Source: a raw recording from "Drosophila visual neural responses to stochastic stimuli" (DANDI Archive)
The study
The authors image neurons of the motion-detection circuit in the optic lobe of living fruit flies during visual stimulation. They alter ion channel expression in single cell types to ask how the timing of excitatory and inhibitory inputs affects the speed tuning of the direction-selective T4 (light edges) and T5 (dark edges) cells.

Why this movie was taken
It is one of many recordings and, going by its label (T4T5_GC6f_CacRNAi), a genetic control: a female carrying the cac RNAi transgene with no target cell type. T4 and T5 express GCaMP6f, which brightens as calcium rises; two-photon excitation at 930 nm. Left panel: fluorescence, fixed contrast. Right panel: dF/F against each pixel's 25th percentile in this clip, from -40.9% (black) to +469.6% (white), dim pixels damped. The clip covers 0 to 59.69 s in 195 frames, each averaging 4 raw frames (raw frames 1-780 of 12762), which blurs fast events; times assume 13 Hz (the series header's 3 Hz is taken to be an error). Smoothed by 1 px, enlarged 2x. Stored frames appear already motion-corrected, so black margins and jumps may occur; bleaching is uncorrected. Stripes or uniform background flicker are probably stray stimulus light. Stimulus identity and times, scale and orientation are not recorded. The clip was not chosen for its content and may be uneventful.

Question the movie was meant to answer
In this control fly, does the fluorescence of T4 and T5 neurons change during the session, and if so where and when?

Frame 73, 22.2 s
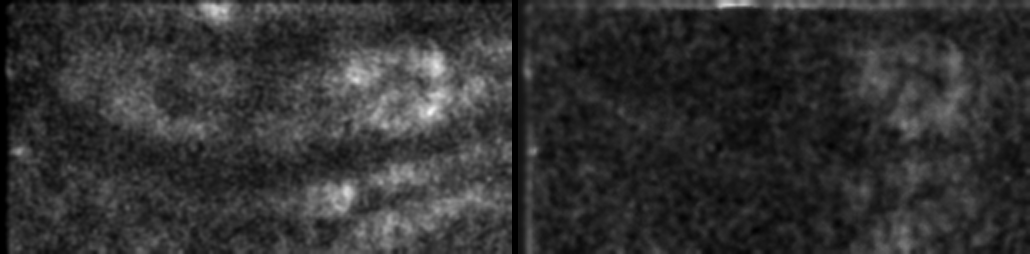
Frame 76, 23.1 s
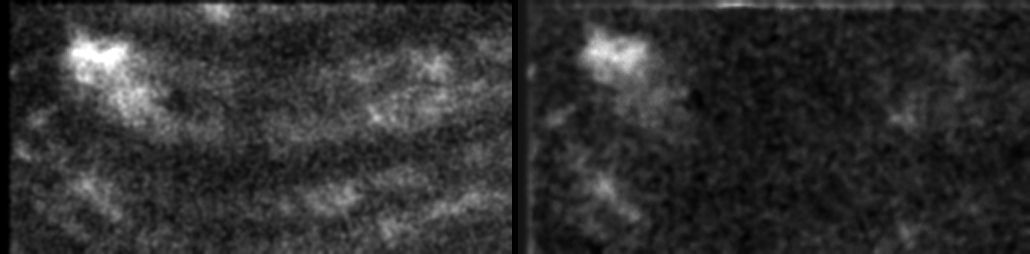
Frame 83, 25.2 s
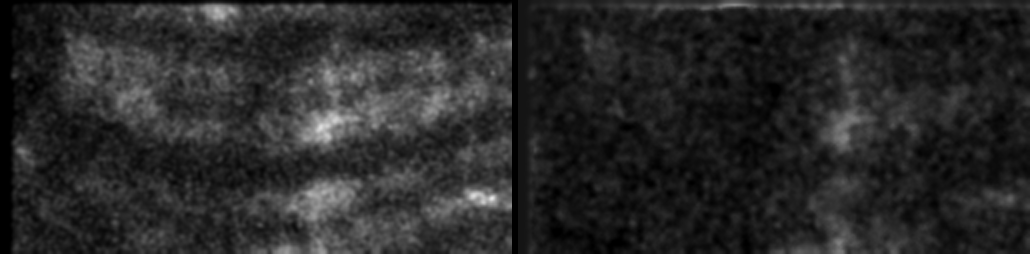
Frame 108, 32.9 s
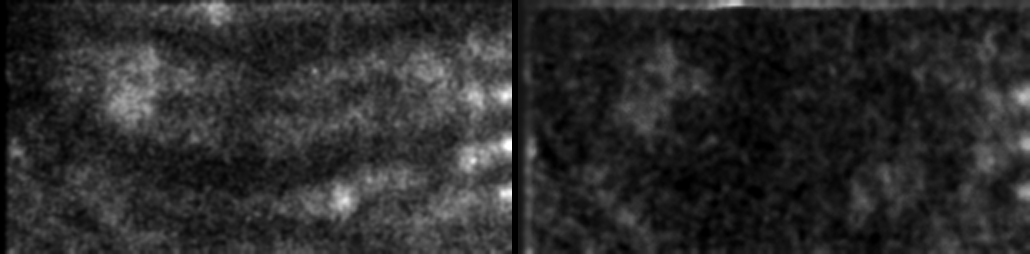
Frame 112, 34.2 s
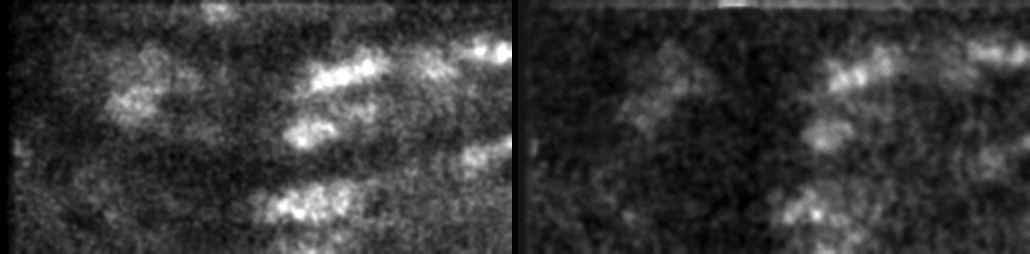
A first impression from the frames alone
The second dark-edge response replays the first in reverse, including 'local' responses the notes treated as separate. Frames: in the first light-falling episode the order is ring-shaped far-side group (22.2 s), near end (23.1 s), mid-band (25.2 s), far-margin spot (about 26 s). In the second it is far-side terminals (about 46 s), mid-band (46.8 s), near end (48.0 s), then a group of similar ring-like outline at about the same place (49.5-51.5 s). The light-rising episodes look roughly mirrored too: far-side clusters come first at 8.6 s and last at 37.2 s. Inference: one edge travelling in opposite directions could explain both the waves and the stationary groups. Terminals on the far side would then view space beyond the near end's receptive fields, so position along the bands would not map simply onto position in the visual field. A fold, an oblique section, a second neuropil in the plane, or several edges on the display could cause this.

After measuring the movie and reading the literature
Fly motion neurons fire in roughly reversed order
When the display darkens a second time, many motion-sensing nerve endings of the fly light up in roughly the opposite order from the first time, as expected if an edge swept one way and then back, but the odd ring-like cluster comes late and weak and is not a true mirror image.

The decisive tests, repeats aligned to a stimulus log and receptive-field mapping, cannot be run on this clip. The strictest available test does not establish reversal for main's dark pair alone (p=0.13). The case rests on region order, the light pair and other flies.

T4 and T5 map visual space in order, so an edge crossing the display should sweep a calcium wave through their terminals, and a returning edge should run it backwards. In the first light-falling episode the ring-like far-side group peaks at 22.5 s, then the near end (23.1 s), mid-band (24.3-25.2 s) and far-margin spot (26.2 s). In the second, the order is margin spot (46.2 s), mid-band (46.5-47.1 s), near end (48.6 s), ring (50.2-51.4 s). Paired times at five non-ring regions add to about 72 s. Outside the ring, 638 of 1,060 pixels do so within 0.8 s. Over all 1,123 pixels, 58% fit this and 36% the best same-order model; 338 fit neither. The light-rising pair mirrors more firmly (68% v 34%, p=0.003).

Other flies: by the strict test the dark pair mirrors in 2 of 5 (one borderline besides) and the light pair in 3 of 5, with sums agreeing with main's; one movie shows neither. Light and dark episodes of one half usually share an order, and stray light follows a common timetable. A shared programme of edges one way and then back explains this best, about 88%. The edges and their direction are inferred.

The title's key site is the weak part. Only 11 of 63 usable ring pixels mirror in the dark pair: the second response is about half as strong, broader and 1-2 s late. In the light pair 48 of 66 do, although that trace has two peaks. The margin spot fires twice in the second episode and a faint line is late in both. So 'replays in reverse' holds for the order of regions, not for the ring's timing, strength or duration. A second border, a non-motion response, a fold or another neuropil remain open. In one other fly an early patch has no clear mirror response.

Four-frame averaging blurs times by about 0.3 s, too little to reorder events seconds apart, but pooling and peak-picking can misassign sites with two humps.

The source paper could not be read; its record does not mention this. The closest opened paper, PMC8769539, already uses response times to edges in many directions to locate T4/T5 receptive fields. The main effect is expected biology; only the ring, in one plane of one fly, is unexplained.

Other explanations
1. Unrelated, separately timed local stimuli: against it, common sums across flies; for it, main's dark pair alone fails the strict test; 7%. 2. Activity spreading within tissue without the display: against it, timing locked to the shared timetable; 1%. 3. Motion, focus, averaging or display artefact: drift about 1 px and local patterns survive background subtraction; 4-frame averaging blurs times by about 0.3 s and could not reorder events seconds apart, but 2 px pooling and peak-picking can misassign sites with two humps; 4%. 4. For the ring: a second edge or border on the display, or onset/offset (non-motion) response. For: it responds twice in the first fall and in the second rise, and its dark response outlasts the mirror time; about 40%, not excluded. 5. For its place: fold, oblique section, second neuropil (anteroposterior axis inverts between medulla and lobula), or cells of another preferred direction; untestable without a z-stack.

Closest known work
Nearest: PMC8769539 (opened at passages): GCaMP6f in T4/T5 terminals, ON and OFF edges in several directions, receptive-field centres back-projected from response times in eight directions after latency correction. Same: response time reports position, so opposite directions give complementary times. Differs: the passages read do not show a single-plane reversal or a ring-like out-of-order group. Left as new: only that unresolved group. PMC5582866 (opened): retinotopic columns, direction selectivity about 0.8 to ON and OFF edges; no wave order in passages read. PMC6797552 (opened): axis inversion between medulla and lobula; anatomy only. PMC5047565 (opened): layer maps for grating directions; no response order in passages read. PMC12488493 (not opened, abstract only): neighbouring topic, preferred directions across the eye.

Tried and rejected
Cannot be run: stimulus-aligned repeats, flash mapping, z-stack (the clip covers 1 cycle plus about 3 s; no log). Stray-light waveform as a direction cue: contaminated by calcium, not used. Diagonal v anti-diagonal bands: right sign for main's dark pair (0.23 v 0.28) and three others, wrong sign for main's light pair (0.39 v 0.33) and not informative or wrong-signed elsewhere. Spearman: right sign in main but p=0.16; positive in 15982445 and 15982856 dark pairs and in 15982856 light pair. Fixed-sum null replaced as main evidence by the best-fit null, which weakened main's dark pair and 15982532. The ring's rise2 trace has two peaks (34.5, 37.5 s), so its light-edge mirror depends on taking the larger. Recurrence of the pattern near 48.9 s rests on about 3 s.

